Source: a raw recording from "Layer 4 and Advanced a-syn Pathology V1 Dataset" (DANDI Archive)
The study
Alpha-synuclein preformed fibrils, which seed Lewy-like aggregates, were injected into mouse primary visual cortex (V1), and neuronal calcium was imaged in vivo: layer 4 at 3-6 months after injection, and a separate Thy1-jRGECO1a group at an advanced stage (11-13 months).

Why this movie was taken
It is one of many runs, spontaneous or with visual stimulation, collected to follow V1 activity. This is a spontaneous run in live Scnn1a-Cre:GCaMP8s mouse 1159, 4 months after injection; the file does not say whether it received fibrils or was a control. Two-photon imaging shows GCaMP8s, targeted mainly to layer 4 excitatory neurons; it brightens when they fire and does not label aggregates. Left: fluorescence, fixed contrast. Right: same field, dF/F against each pixel's 30th percentile in this clip, black 0% to white +107%; fine speckle is noise, embossed edges are tissue motion. Recorded at 10 Hz; raw frames 99-698 of 3000, 4 averaged per frame (about 0.4 s), 150 frames, 0-59.6 s of clip time. Frames were rigidly aligned (largest shift 6 px), downsized and smoothed; residual motion and bleaching are uncorrected. Scale is not recorded; orientation may be rotated or mirrored.

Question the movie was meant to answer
Without a visual stimulus run, which cells in this field change calcium signal, when, and are changes isolated or shared?

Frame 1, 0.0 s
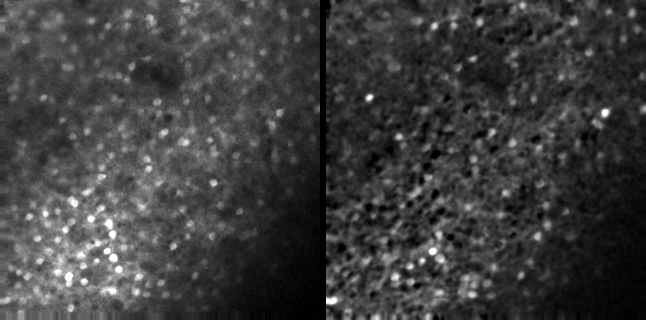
Layer 4 excitatory neurons of mouse V1 are firing sparsely and unevenly here, with no population-wide event. These small, densely packed cells normally receive visual drive from the thalamus, excite one another locally and pass activity mainly to layer 2/3, while inhibitory interneurons, not targeted here, restrain them. Spikes open voltage-gated calcium channels, and GCaMP8s reports the calcium that enters, rising quickly and fading more slowly, so each bright soma reflects recent firing. Without a stimulus run, activity must come from ongoing thalamic and cortical input and from behavioural state. In other work, alpha-synuclein aggregates alter synapses and excitability, but this animal's treatment is unknown, so nothing here can be assigned to pathology.

Many labelled somata sit in a haze of neuropil, probably their dendrites and axons plus out-of-focus cells. The brightest group in raw fluorescence may reflect expression, focus or resting calcium rather than firing. In dF/F, a few somata within that group stand well above baseline, as do isolated cells far from it, while most neighbours are only weakly raised. Soma-sized dark spots are at or below their own baseline, suggesting neurons quieter now than later, though a small focus shift could do the same. One frame cannot show whether the active cells fired together.

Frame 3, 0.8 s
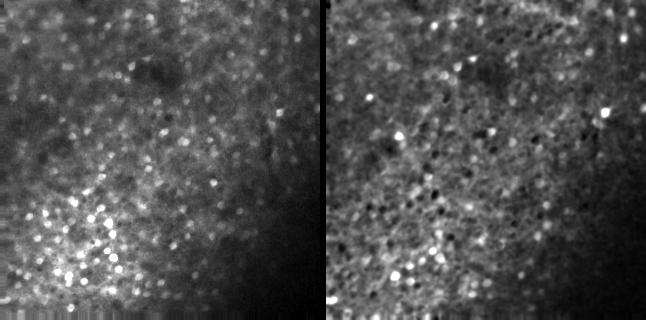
A shared, low-amplitude rise now joins the sparse firing: between 0.4 and 0.8 s the neuropil brightens across most of the labelled tissue, while much of the soma-to-soma pattern persists. The calcium is probably in the dendrites and axons of many layer 4 cells responding to common thalamic or recurrent input, perhaps with a change in arousal. Many dark somata become less distinct, but out-of-focus neuropil light over them, or a small focus shift, could do this without their firing.

Individual neurons keep their own timing. One in the bright group climbs steadily from 0 s; of two neighbours there, one strengthens by 0.4 s then eases while the other slowly fades. Two cells bordering the dark patch, possibly a blood vessel, also brighten, and an isolated cell above the bright group and another near the far edge rise mostly by 0.8 s. These increases suggest new spikes, whereas cells that stay bright may be still firing or clearing calcium slowly.

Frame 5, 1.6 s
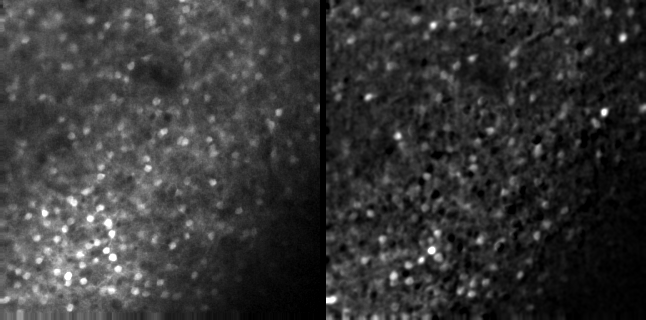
The shared rise is ending: calcium in the neuropil falls across the labelled tissue at 1.2 s and again by 1.6 s. The common drive to layer 4 has probably eased, leaving pumps and exchangers to clear calcium from dendrites and axons while GCaMP8s unbinds it. The dark somata stand out again as the haze recedes, which fits the idea that neuropil light had covered them. However, embossed edges along a vessel-like line show that the tissue moved slightly, so a focus change may contribute.

Individual neurons do not all follow this decline. In the bright group, one soma stays strong and a small neighbour brightens by 1.2 s and largely holds, suggesting added or continued spiking, while another nearby fades mainly after 1.2 s. The isolated cell above the group and the cells bordering the dark patch also weaken, probably as firing slows. The active cell near the far edge remains bright, so sparse, cell-specific activity outlasts the shared event.

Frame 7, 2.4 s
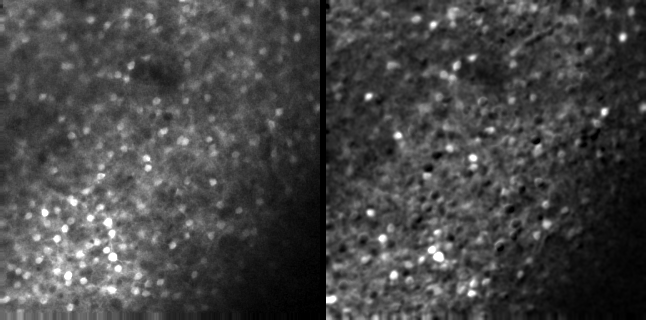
A second shared rise begins, about 1.6 s after the first was near its height. Neuropil calcium stays low at 2.0 s, then climbs across most of the labelled tissue by 2.4 s, so common thalamic or recurrent drive has probably returned to many layer 4 cells at once. Embossed edges around somata show some tissue movement, which could contribute but would not readily explain the strongest single-cell rises.

Some neurons start before this shared rise. In the bright group, the soma touching the persistently active one brightens by 2.0 s and surges by 2.4 s, and the upper cell of a mid-field pair follows the same course, as expected if each adds spikes over successive frames. Cells bordering the dark patch rise mainly by 2.4 s; having also brightened during the first event, they may share its drive. Meanwhile the cell near the far edge dims and the small neighbour in the bright group stays weaker than at 1.6 s, so recruitment is selective.

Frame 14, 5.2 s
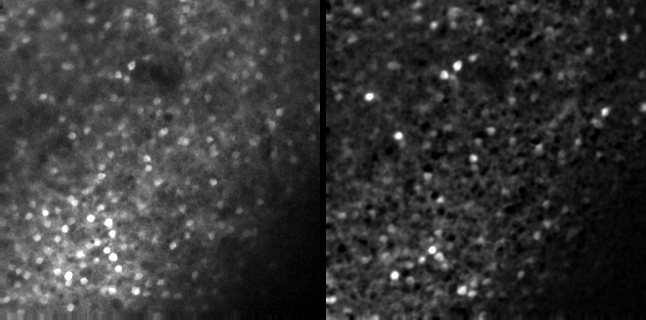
The second shared event peaks and then subsides, and a small group of neurons becomes active again without another field-wide rise. Neuropil calcium stays high through 2.8-3.2 s, drops by 4.0 s, holds until 4.8 s and eases again at 5.2 s, probably because common drive has weakened and calcium is being cleared.

Within the event, recruitment is staggered. A cell near the top edge surges by 2.8 s, and one of the four cells bordering the dark patch follows by 3.2 s; both then decline. The surging neuron in the bright group also falls sharply by 4.0 s while its persistently active neighbour holds, so their firing is separable.

At 4.8 s, two other cells beside the dark patch and two isolated cells to one side brighten together and stay bright as the haze falls. That suggests renewed spiking in a selective, perhaps co-driven subset rather than neuropil contamination, though slight focus shifts may contribute. One lower bright-group cell brightens only at 5.2 s.

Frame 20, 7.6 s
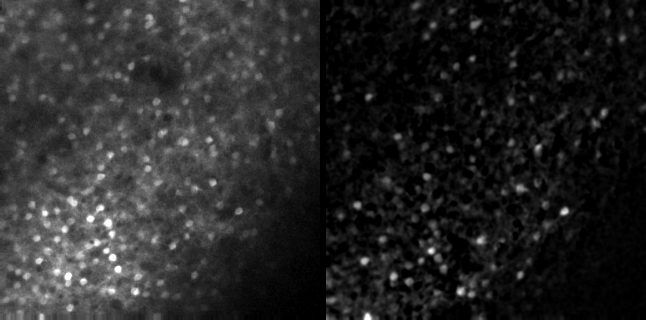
A third shared event rises and collapses, while active neurons turn over around it. Neuropil calcium climbs from 5.6 s, peaks near 6.4 s and falls steeply by 7.2-7.6 s to its lowest level so far, probably as common thalamic or recurrent drive builds and then withdraws. The dark patch brightens in nearly the same proportion as its surroundings, so it offers no evidence against a field-wide brightness change. It could still be an unlabelled vessel: in other V1 imaging, neuropil light contaminates vessel lumens at about 0.6 of the surrounding signal (PMC5519560). Tissue movement may also contribute.

The subset active at 4.8 s drops out: the cells beside the dark patch weaken by 6.0 s and the two isolated cells fade progressively, as expected when firing slows and calcium is cleared. Two neurons at the outer side of the bright group take over, one building from 5.6 s and the other jumping at 6.4 s. Another, on the group's opposite side, brightens mainly at 7.2 s, and a cell near the dim tissue margin strengthens through 7.6 s. These late rises against falling neuropil suggest cell-specific spiking.

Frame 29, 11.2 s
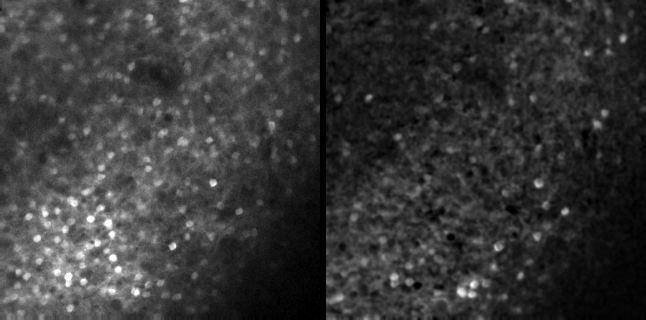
A fourth shared event begins after the longest quiet stretch so far. Neuropil calcium flickers up to 8.4 s, drops by 8.8 s and stays low through 10.4 s before rising across the labelled tissue by 10.8-11.2 s, in similar proportion in the bright group, the middle of the field and the dark patch. Common drive has probably returned. Embossed edges at 10.4 s suggest the animal moved just beforehand, so arousal could contribute, but so could a focus shift.

During the lull, firing stays cell-specific. One lower bright-group neuron is strongest at 8.4-8.8 s and then decays, an isolated cell peaks around 8.0-8.8 s, and the cell near the dim margin slowly fades, as expected when spiking slows and calcium is cleared. With the new event, a tight cluster at the bright group's lower side and two cells toward the dim margin jump together, suggesting shared recruitment. Many other somata merge into the haze, and a few fall below baseline; defocus explains this at least as well as silencing.

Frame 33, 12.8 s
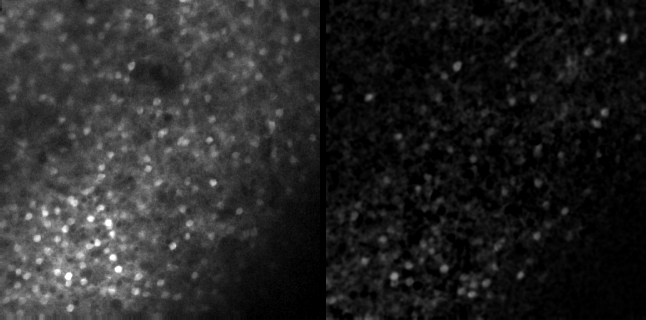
The fourth shared event holds for about 0.8 s and then collapses. Neuropil calcium stays high through 12.0 s, when it also reaches further into tissue beyond the dark patch, then drops sharply by 12.4 s and again by 12.8 s. As after the earlier events, common drive has probably been withdrawn and calcium is being cleared. Tissue movement around 12.0 s may add to the change.

Neurons recruited at its onset do not share one time course. The tight cluster below the bright group dims from 11.6 s, as do two cells toward the dim margin, suggesting brief firing followed by calcium decay. A cell beside that cluster instead strengthens until 12.0 s, while a bright-group soma builds from 11.6 s and stays raised at 12.8 s. One cell bordering the dark patch jumps at 12.0 s and remains above baseline. These later rises, along with the still-active cell near the far edge, suggest selective spiking that outlasts the shared drive.

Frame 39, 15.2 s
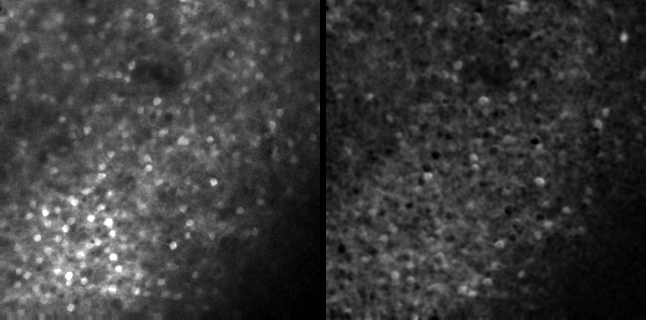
A fifth shared event begins after about 2 s of mostly low neuropil calcium. The haze is low at 13.2 s, rises modestly around the bright group at 14.0 s, drops to its lowest at 14.4 s, then climbs through 14.8 s to a broad, strong rise at 15.2 s, about 23% above the 14.4 s level. The dark patch follows the same course, so it does not mark out labelled tissue from the rest. Common drive has probably returned. However, streaked edges at 14.4 s and crescent-edged somata at 15.2 s show tissue movement, so the 14.4 s dip may be partly focus, and a movement-linked change in arousal is possible.

In the lull, the bright-group somata and the cell bordering the dark patch fade, as expected when spiking slows. One cell toward the dim margin instead peaks near 13.6 s before fading, while the far-edge cell stays active. A soma above the bright group strengthens by 14.8 s and holds, perhaps by firing, though displacement could contribute. Sharp dark somata within the raised haze may be defocused rather than silenced.

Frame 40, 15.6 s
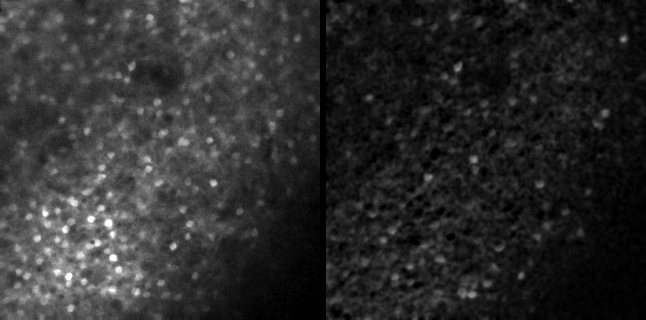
The fifth shared event falls back partway within about 0.4 s of its strongest frame: field-wide fluorescence drops by about 10%, roughly half of the preceding climb, and neuropil calcium stays above its 14.4 s low. Common drive may have weakened and calcium begun to clear. However, the bright crescents on several somata switch to the opposite side, so the tissue is moving back, and a focus change probably exaggerated both this brief peak and its fall. New dark somata also appear below the active cell above the bright group, while some earlier ones vanish; such rapid turnover favours displacement over silencing.

Selected neurons stay raised as the haze recedes. The cell above the bright group and the upper member of the mid-field pair hold, while that pair's lower cell fades. One cell bordering the dark patch strengthens, probably through renewed spiking. The far-edge cell weakens, and an isolated cell below the dark patch falls almost to background, so its 15.2 s signal may have been largely motion.

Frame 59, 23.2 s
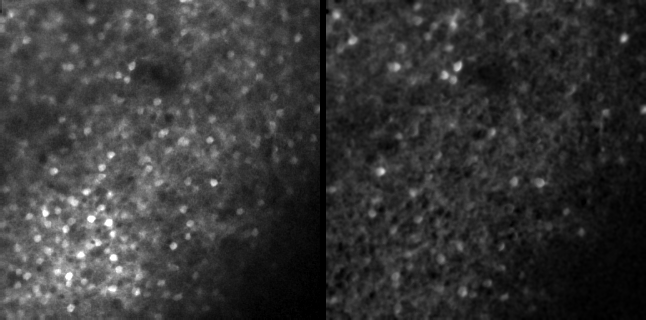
Shared activity pulses, sinks into its deepest lull so far, then builds again with a strongly active local subset. Neuropil calcium is high at 16.0 s, low at 16.4 s and high again at 17.2 s, then falls to its lowest at 19.2 s, most completely in the bright group. Common drive has probably returned twice before withdrawing. The haze is back by 20.0 s, dips at 20.4 s and stays raised from 21.2 to 23.2 s; embossed edges near 20.4-20.8 s allow either a movement-linked arousal change or a focus contribution.

Recruitment is selective. One outer bright-group cell jumps at 16.0 s and outlasts that pulse, fading by 18.0 s, as expected after a spike burst. Beside the dark patch, one bordering cell and an adjacent pair, faint at 19.2 s, are strong by 20.0 s. A second bordering cell and an isolated cell above the bright group surge by 21.2-22.0 s, and a third bordering cell joins by 23.2 s. These compact rises greatly exceed the haze, suggesting successive spiking, perhaps under shared local input. The far-edge cell, weak since 16.8 s, also returns by 23.2 s.

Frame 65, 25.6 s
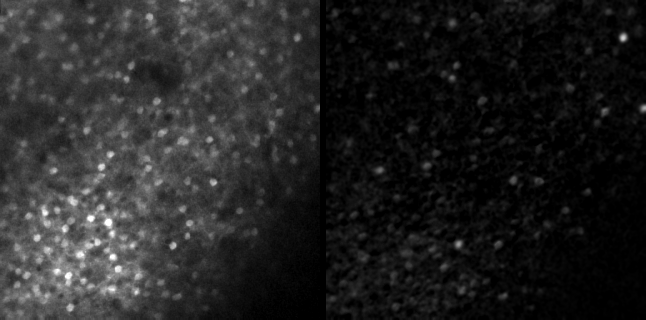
The shared rise that was high at 23.2 s ends in steps, and activity narrows to a few neurons. Neuropil calcium falls by 23.6 s, declines further through 24.8 s, recovers slightly around the bright group at 25.2 s, then drops almost to baseline at 25.6 s, probably as common drive withdraws and calcium is cleared.

The cells recruited together switch off at different rates. The adjacent pair, one of the three cells bordering the dark patch and two mid-field cells fade mostly by 24.0 s. The lowest bordering cell stays visible longer, and the isolated cell above the bright group remains strong through 24.8 s. Because GCaMP8s is known to decay within a second or so after brief firing, that cell probably kept spiking.

Two neurons run against the decline: one at the outer margin of the bright group surges at 24.0 s, then wanes after 24.8 s, while one near the far edge strengthens by 24.4 s and stays brightest at 25.6 s. With the neuropil nearly dark, this points to cell-specific firing rather than shared drive.

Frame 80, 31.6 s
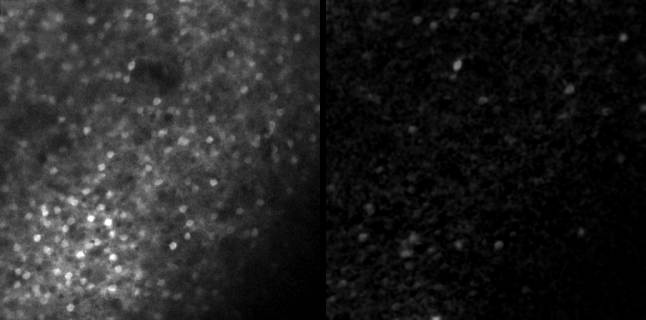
A modest shared event rises and fades, and one neuron beside the dark patch outlasts it. Neuropil calcium is almost absent at 26.4 s, where embossed texture means focus may exaggerate the low, and stays low at 27.6 s. It then rises broadly by about 9% at 28.8-29.6 s, drops by 30.4 s and is near baseline at 31.6 s. Common drive probably returned weakly and withdrew; the dark patch brightens in similar proportion, as it would if neuropil light spread over it.

Two cells bordering the patch brighten with this event. The lower fades by 31.6 s, while the upper is visible by 29.6 s and strongest at 31.6 s; its rise against falling neuropil suggests continued or renewed spiking. A bright-group cell rises by 28.8 s, weakens by 30.4 s, then partly recovers beside a newly raised neighbour. The brightest far-edge cell fades by 27.6 s, partly recovers around 29.2-30.0 s, then dims, whereas the bright group's outer-margin cell persists, dipping near 28.4 s and recovering with the haze.

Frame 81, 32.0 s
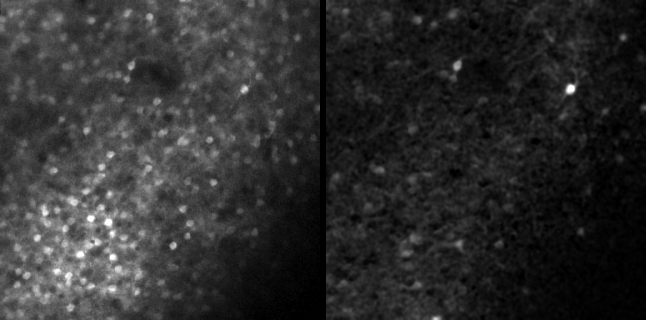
Another shared rise begins within 0.4 s, and one neuron on the side of the dark patch away from the bright group fires far more strongly than the rest. Already faintly raised at 31.6 s, its soma more than doubles its resting fluorescence and becomes the strongest dF/F signal in the field. Thin processes now extend from it, probably dendrites where back-propagating spikes and synaptic input let calcium in. A rapid burst of spikes fits this better than a focus change, because nearby somata show no comparable jump.

Neuropil calcium rises by about 10% across the field, the dark patch included, so common drive has probably returned. One bright-group cell also shows a tapered process. Fine fibres and new dark soma-sized spots appear together, however, so a slight focus shift may contribute; it could also explain why another bright-group cell disappears. The upper cell beside the dark patch stays raised without a comparable surge.

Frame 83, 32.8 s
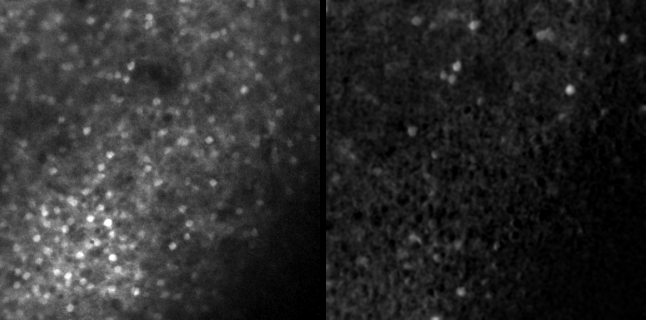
The strongly firing neuron beyond the dark patch is winding down while a few others switch on, and the shared rise holds. Its soma stays near peak at 32.4 s, then dims clearly by 32.8 s, probably as its burst ends and calcium is cleared. Its thin processes fade earlier, by 32.4 s; dendrites can clear calcium faster than somata because of their high surface-to-volume ratio, but they may also have left focus.

Beside the dark patch, two small neighbours of the persistently raised upper cell strengthen over successive frames, making an active trio. This suggests shared local input, though not synchronous onset. A mid-field cell also climbs, while a cell near the top edge, an adjacent, probably two-cell patch and one below the bright group appear mainly at 32.8 s.

Neuropil calcium eases only slightly. Dark soma-sized spots and fine embossing spread by 32.8 s, so a focus shift may contribute to the abrupt appearances and to the loss of the tapered bright-group cell.

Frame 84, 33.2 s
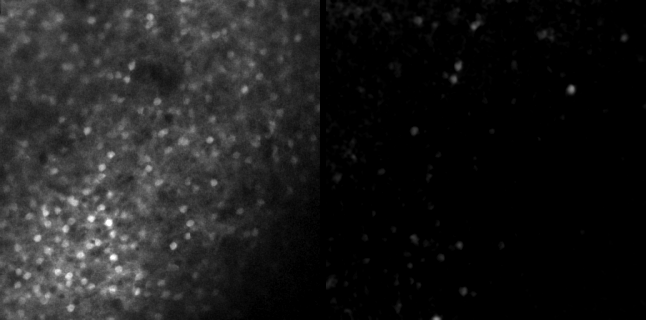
The shared rise ends abruptly, leaving layer 4 with a sparse set of raised neurons. Field-wide fluorescence falls by about 17% within 0.4 s, taking neuropil calcium to or below baseline across nearly all labelled tissue, slightly lower than in the lull near 19.2 s. Common drive has probably withdrawn while calcium is cleared. The tissue also shifted slightly, so focus may exaggerate the speed and depth of the fall.

The neuron that burst beyond the dark patch dims by about a third, part of it the lost haze, but remains among the strongest signals, suggesting residual calcium or some continued spiking. In the trio beside the patch, the outer small cell nearly disappears while the other two stay visible, so their activity separates. The mid-field cell, the probable two-cell patch and the cell below the bright group weaken. A few bright-group somata remain faintly raised without surging, probably clearing calcium after modest firing. Dark somata no longer stand out because their surroundings have fallen too, which is not evidence that they fired.

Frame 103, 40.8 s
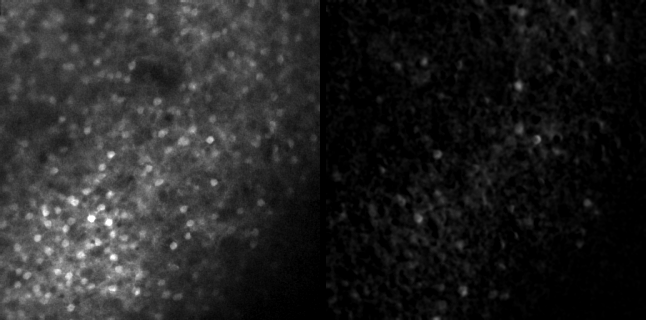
Layer 4 stays mostly quiet for about 5 s, broken by one brief shared rise, and then another modest one begins. Neuropil calcium is near baseline until 34.8 s, jumps by about 7% at 35.2 s and is gone by 35.6 s; embossed texture means tissue movement probably contributes. It stays low through 38.4 s, rises around the bright group by 39.6 s, peaks more widely at 40.4 s and is already falling at 40.8 s. Common drive may have returned briefly, then more slowly, though streaks at 39.6 s and crescent-edged somata at 40.8 s again show movement.

The burst neuron beyond the dark patch fades to about a quarter above its resting level by 34.8 s, rises again at 35.2 s by more than the haze does, and is nearly lost by 36.8 s. That suggests renewed spiking rather than slow clearance alone, although focus could add to it. The trio beside the patch fades sooner. Other single cells brighten at different times: one near the burst neuron at 35.2 s, another beside the patch at 36.8 s. By 40.8 s, a cell bordering the patch's far side and one above the bright group stand out, suggesting selective recruitment; the crescent-edged mid-field cell is less certain.

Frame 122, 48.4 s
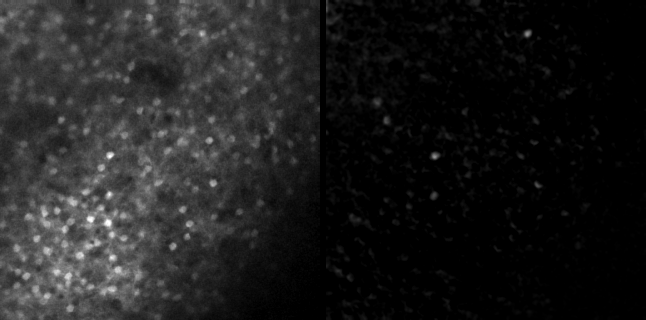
Layer 4's shared signal is low but pulsed, while two neurons fire strongly with staggered onsets. Neuropil calcium is below baseline at 41.6-43.2 s, rises by about 13% at 43.6 s, falls to its lowest near 44.8 s, and returns briefly at 46.4 and 48.0 s. Common drive may come and go, although uncorrected bleaching deepens these lows and the tissue is shifting, as widespread embossed edges near 46.0 s show.

A neuron above the bright group, only modestly raised at 40.8 s, climbs at 41.2 s and by 42.0 s is the strongest signal in the field, brightening in raw fluorescence too, as expected from a spike burst. It stays near this level until 44.0 s, then declines but remains visible at 48.4 s, too long for GCaMP8s decay alone, so some spiking probably continued.

A second neuron beyond the dark patch, distinct from the one that burst at 32.0 s, begins at 43.2 s and more than doubles its fluorescence by 43.6-44.0 s. Thin processes, probably dendrites, light up with its soma. It dips at 44.8 s, recovers and stays strong to 46.4 s, fitting repeated bursts rather than one slow rise.

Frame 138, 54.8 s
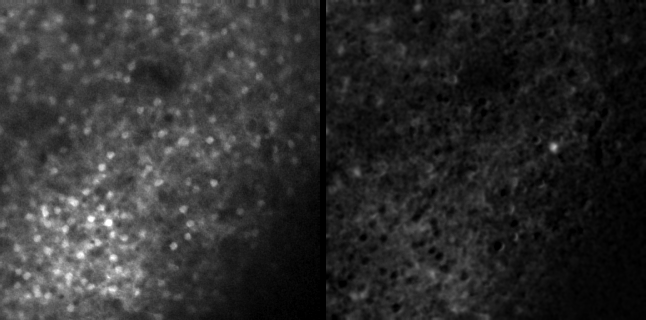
Layer 4 goes through another shared event, a quiet spell with one brief, mostly bright-group rise, and then a sharp new event. Neuropil calcium spreads by 49.6 s, is broadest at 50.4 s and collapses by 51.2-51.6 s. It lifts briefly at 53.2 s, mainly in and around the bright group, nearly vanishes at 53.6 s, then climbs across the whole field by 54.8 s, about 27% above that low. Common drive has probably returned and withdrawn repeatedly, though bleaching may deepen the lows.

Single cells follow separate courses. The neuron above the bright group fades through 50.4 s and is lost by 51.6 s, ending its long active spell. The one beyond the dark patch wanes by 51.6 s but brightens again at 52.4 s, when the field is quiet, which suggests renewed spiking. One at the bright group's outer edge brightens at 51.6 s, without shared drive, then fades. At 54.8 s a cell well to one side of the bright group surges far above the haze, fitting a spike burst. Dark somata in the raised haze are cell bodies that do not share its rise; crescent edges show that the tissue also moved.

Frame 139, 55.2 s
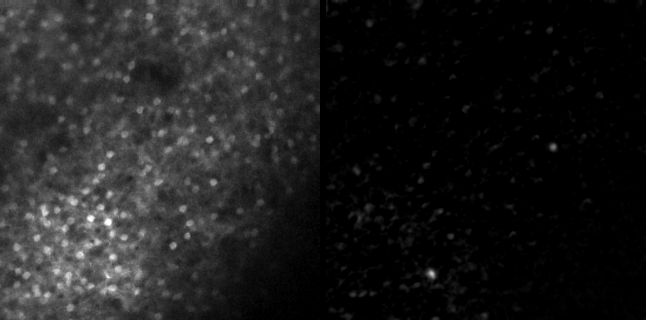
The sharp shared rise is gone within 0.4 s, leaving two strongly raised neurons in otherwise quiet layer 4. Field-wide fluorescence drops by about 15%, taking neuropil to or below baseline nearly everywhere, with only weak patches left in the bright group. Withdrawal of common drive and rapid calcium clearance may explain it, and a small tissue shift may exaggerate it. The contrast reverses, from dark somata in raised haze to faint soma-sized spots in dark neuropil, because cell bodies rise and fall less than the neuropil around them; the faint spots cannot be taken as many cells firing together.

A neuron low in the bright group, already rising at 54.8 s, strengthens to the strongest dF/F signal in the field. No neighbour rises comparably, so a cell-specific spike burst is likely, although motion may add to its size. The cell that surged at 54.8 s dims by about a third, part of it the lost haze, but stays bright, suggesting residual calcium or some continued spiking after its own burst.

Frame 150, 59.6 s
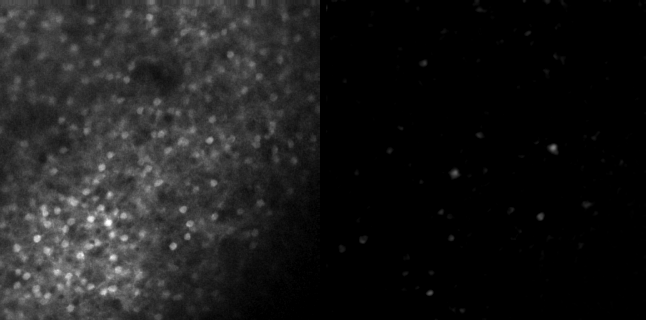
Layer 4 ends the clip sparsely active after two more brief, field-wide rises. Neuropil calcium climbs to 56.8 s and again at 58.8 s, each time about 15% above the preceding low, and is near or below baseline at 57.6 s and 59.6 s. Common drive may have come and gone twice. Embossed texture shows that the tissue also shifted, which may add to the changes, whereas dark somata are expected wherever cell bodies do not share the haze. Bleaching may deepen the final low.

Neurons low in the bright group fire in turn: the one that surged at 55.2 s fades by 56.0 s, then a neighbour just below it surges by 56.8 s, also brightening in raw fluorescence, before declining. The cell that surged at 54.8 s nearly disappears at 55.6-56.0 s, perhaps partly displaced, but is strong again from 57.6 s, implying renewed spiking. A mid-field cell appears at 57.6 s, dips, and is raised at 58.8-59.6 s. Both stand out between and within the haze rises, so cell-specific firing persists whether or not the haze rises are truly shared.

